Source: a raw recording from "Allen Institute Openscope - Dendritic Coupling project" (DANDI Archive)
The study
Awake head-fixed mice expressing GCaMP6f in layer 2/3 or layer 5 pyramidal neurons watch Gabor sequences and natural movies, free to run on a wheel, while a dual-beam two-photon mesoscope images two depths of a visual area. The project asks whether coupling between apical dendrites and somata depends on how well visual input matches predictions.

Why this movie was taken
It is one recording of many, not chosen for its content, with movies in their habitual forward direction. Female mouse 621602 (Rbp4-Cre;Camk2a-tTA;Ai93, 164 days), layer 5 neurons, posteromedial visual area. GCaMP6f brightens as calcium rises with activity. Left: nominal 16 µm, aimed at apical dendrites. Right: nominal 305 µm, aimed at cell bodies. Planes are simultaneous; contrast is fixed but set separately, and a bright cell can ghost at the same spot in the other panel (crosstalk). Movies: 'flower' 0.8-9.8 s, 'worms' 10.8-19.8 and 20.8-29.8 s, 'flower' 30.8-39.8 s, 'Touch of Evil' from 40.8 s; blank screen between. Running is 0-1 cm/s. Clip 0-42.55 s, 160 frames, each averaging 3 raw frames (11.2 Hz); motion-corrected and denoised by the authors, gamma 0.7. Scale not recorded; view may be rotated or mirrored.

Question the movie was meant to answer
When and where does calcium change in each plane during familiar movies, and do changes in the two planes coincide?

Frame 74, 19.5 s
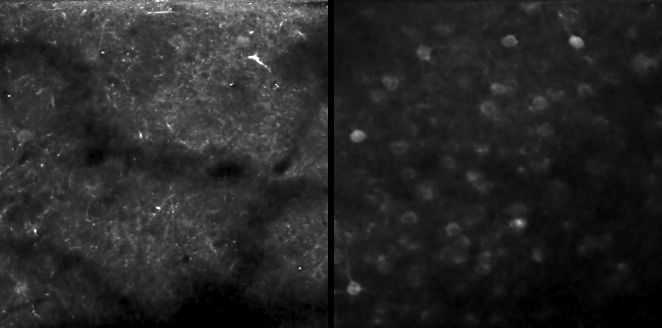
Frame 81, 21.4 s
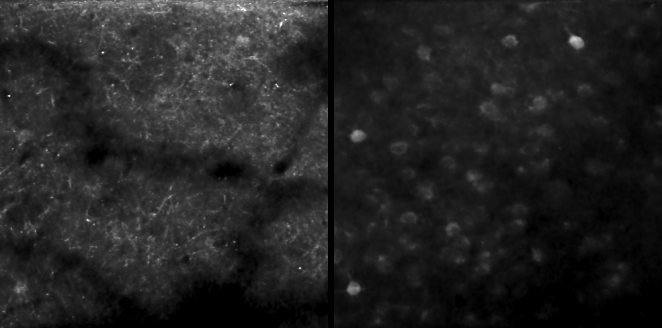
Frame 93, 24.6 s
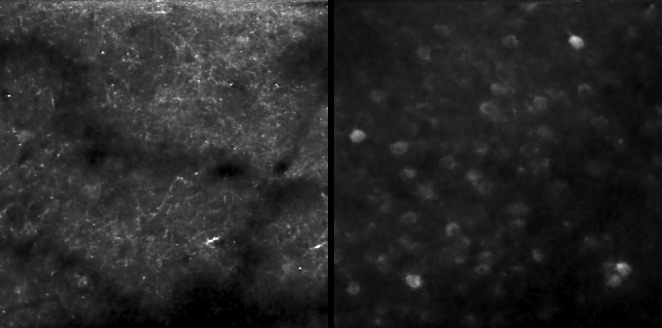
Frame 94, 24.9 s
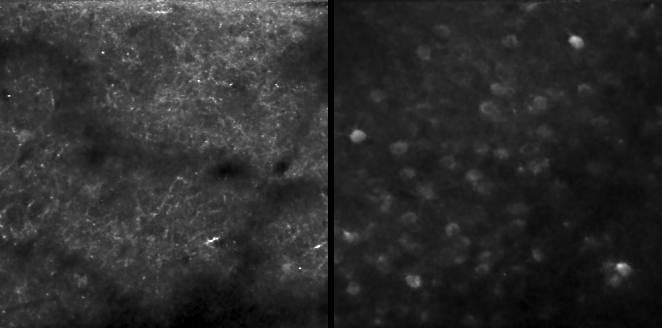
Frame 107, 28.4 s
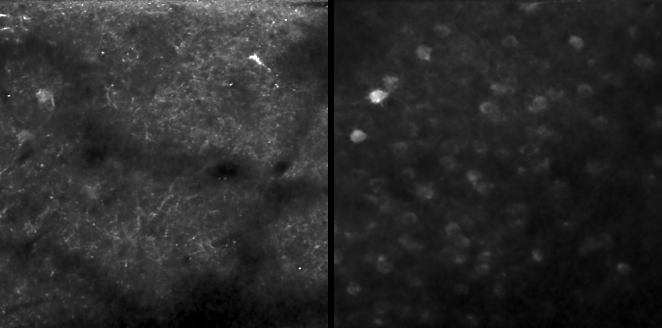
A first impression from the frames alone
A forked tuft segment and one small soma are active together twice, and the tuft appears first the first time. Seen: the thick forked segment flares from about 19.0 s (frame 72) and is bright at 19.3 s, when this soma is not visible. The soma appears as a clear ring at 19.5 s (frame 74). At 28.4 s (frame 107) the same segment and a soma at the same place light together. The notes offered this neighbour as a candidate at 28.4 s but did not link it to the ring at 19.5 s. The soma also lit at 1.1 s without the segment, so the link is not obligatory. Inference: if they are one neuron, the 19 s event is a tuft-first event, as expected when tuft input or a dendritic calcium spike precedes somatic firing. The segment lies far from the soma, so crosstalk does not explain it. Two coincidences can still be chance, and a faster rise in thin dendrites could mimic a lead.

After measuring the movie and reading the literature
Forked branch leads small cell once; pairing unproven
A forked dendrite near the brain surface flares half a second before a small deeper cell body once and together with it once, but the two part company at the cell's other two flares and each has at least one other partner that fits as well or better in this clip, so nothing shows that a dendrite led its own cell.

The decisive tests, full-rate traces over the session and a traced trunk, cannot be run on this excerpt (480 of 44,122 raw frames, three averaged per frame), and the pairings I prefer did not repeat in the two other movies of this mouse. The conclusion is that a dendrite-first event is not supported, not that it is disproved.

Seen: a forked tuft segment rises at frame 72 and peaks at 73; a small deep soma is flat until 74 and peaks at 75. At 106-107 they rise together. Half-rise lags are 0.53 s and 0.01 s, so the lead is in 1 of 2 events. No movement jump falls there, the sites are far apart, and saturation clips the segment's peak but not its onset. Averaging could create a lead below one frame, not readily this two-frame one; the authors' denoising was not testable.

Three clips give 4 soma events, 2 with the segment, and 4 segment events, 2 with the soma. The soma's largest event, at frames 2-4, leaves the fork flat; the focal plane was slightly different then, but the fork's patch still matched (r 0.81-0.83). A day later the soma fired strongly with the fork's patch in register (r 0.92) and the fork silent.

Other partners exist. Branch (63,14) follows the small soma in 3 of 3 events here and is the only one of 303 with exactly its onsets; family-wise P is 0 of 151 for correlation. However, dropping the opening burst leaves it only just ahead of the fork (0.69 against 0.65, P 0.24), branch (17,40) shares all three onsets plus one, and in 15983551 the branch missed the soma's only event, although its patch matches poorly there (0.41). The fork in turn is tracked by a dim body near the edge at (312,63), in 2 of 2 events within about 0.03 s, first of 169 candidates, but family-wise P is 0.17 and they disagree in 2 of 2 body events in 15983551 and 2 of 2 fork events in 15983576. Chance pairings are common: under shifts, some soma matches two segment onsets within two frames 46% of the time.

Inferred, untested: fork and small soma are different neurons (about 75%), whose events fell half a second apart once and together once. Whether they share drive is unknown. The claim covers this one segment and soma only.

PMC6974354 already reports that tuft and soma events nearly coincide in layer 5, with peak offsets of s.d. 0.28 s, and that many somatic events fade before the tuft. One 0.53 s offset lies within that spread. The record reports nothing on this event, and nothing new is established.

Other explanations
1. Tuft-first event in one neuron (first reader), about 8%. For: 2 of 2 segment events in this clip followed by the soma; no crosstalk; fork remains runner-up branch without the first event. Against: lead in 1 of 2, segment missing at 2 of 4 soma events, soma missing at 2 of 4 segment events.
2. One neuron, with local fork spike at 72-73 and a global event at 74-75, about 5%. For: (63,14) and soma rise together at 74. Against: edge body tracks the fork frame by frame in both events. Not excluded.
3. One neuron, with the lead made by faster thin-dendrite kinetics or clipping, about 5%. Against: does not readily give 0.53 s once and 0.01 s once.
4. Two neurons sharing drive late in 'worms' (7.3-8.7 s of play, about 1 s apart between plays): a version of the best explanation; untestable with two plays.
5. Pure chance between cells, likewise a version of it: under shifts, some soma matches both segment onsets within 2 frames 46% of the time.
6. Motion, spliced frames or crosstalk, about 2%: distant positions, no jump at these frames.

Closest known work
Nearest: PMC6974354 (opened at passages), layer 5 V1 neurons with soma, trunk and tuft imaged semi-simultaneously. Same: nearly all tuft events are seen in the soma, about 40% of somatic events fade before the tuft, coincident peaks differ by about 0 s with s.d. 0.28 s, so single 0.53 s offsets already lie within its 95% range. Differs: identified neurons, compartments 170 µm apart, V1; here PM, no trace, pairing by timing only.
PMC10860604 (passages): somata and dendrites as separate populations, not the same cells.
PMC13537764 (passages): frontal cortex tuft locked to a cue, soma timing more variable; populations.
PMC10192216 (one passage): earlier OpenScope descriptor.
Left as new: nothing established.

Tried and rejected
Whole-segment mask (mixes in the horizontal process). Deep partners (226,15) and (239,17): active at 72, silent at 106. Branches such as (221,268), r 0.78: only in the opening burst. Single-pair shift null for (63,14) (maximum 0.33) replaced by the family-wise null (95% 0.78, maximum 0.80). Lag survey over onset-matched pairs: too mixed with chance pairs for a claim. Attempted replication of (63,14)-soma and fork-edge pairs in two movies: failed. Needed but not possible here: unaveraged 11.2 Hz traces (3 raw frames are averaged to 0.268 s), the full session (480 of 44,122 raw frames are shown), a structural stack.

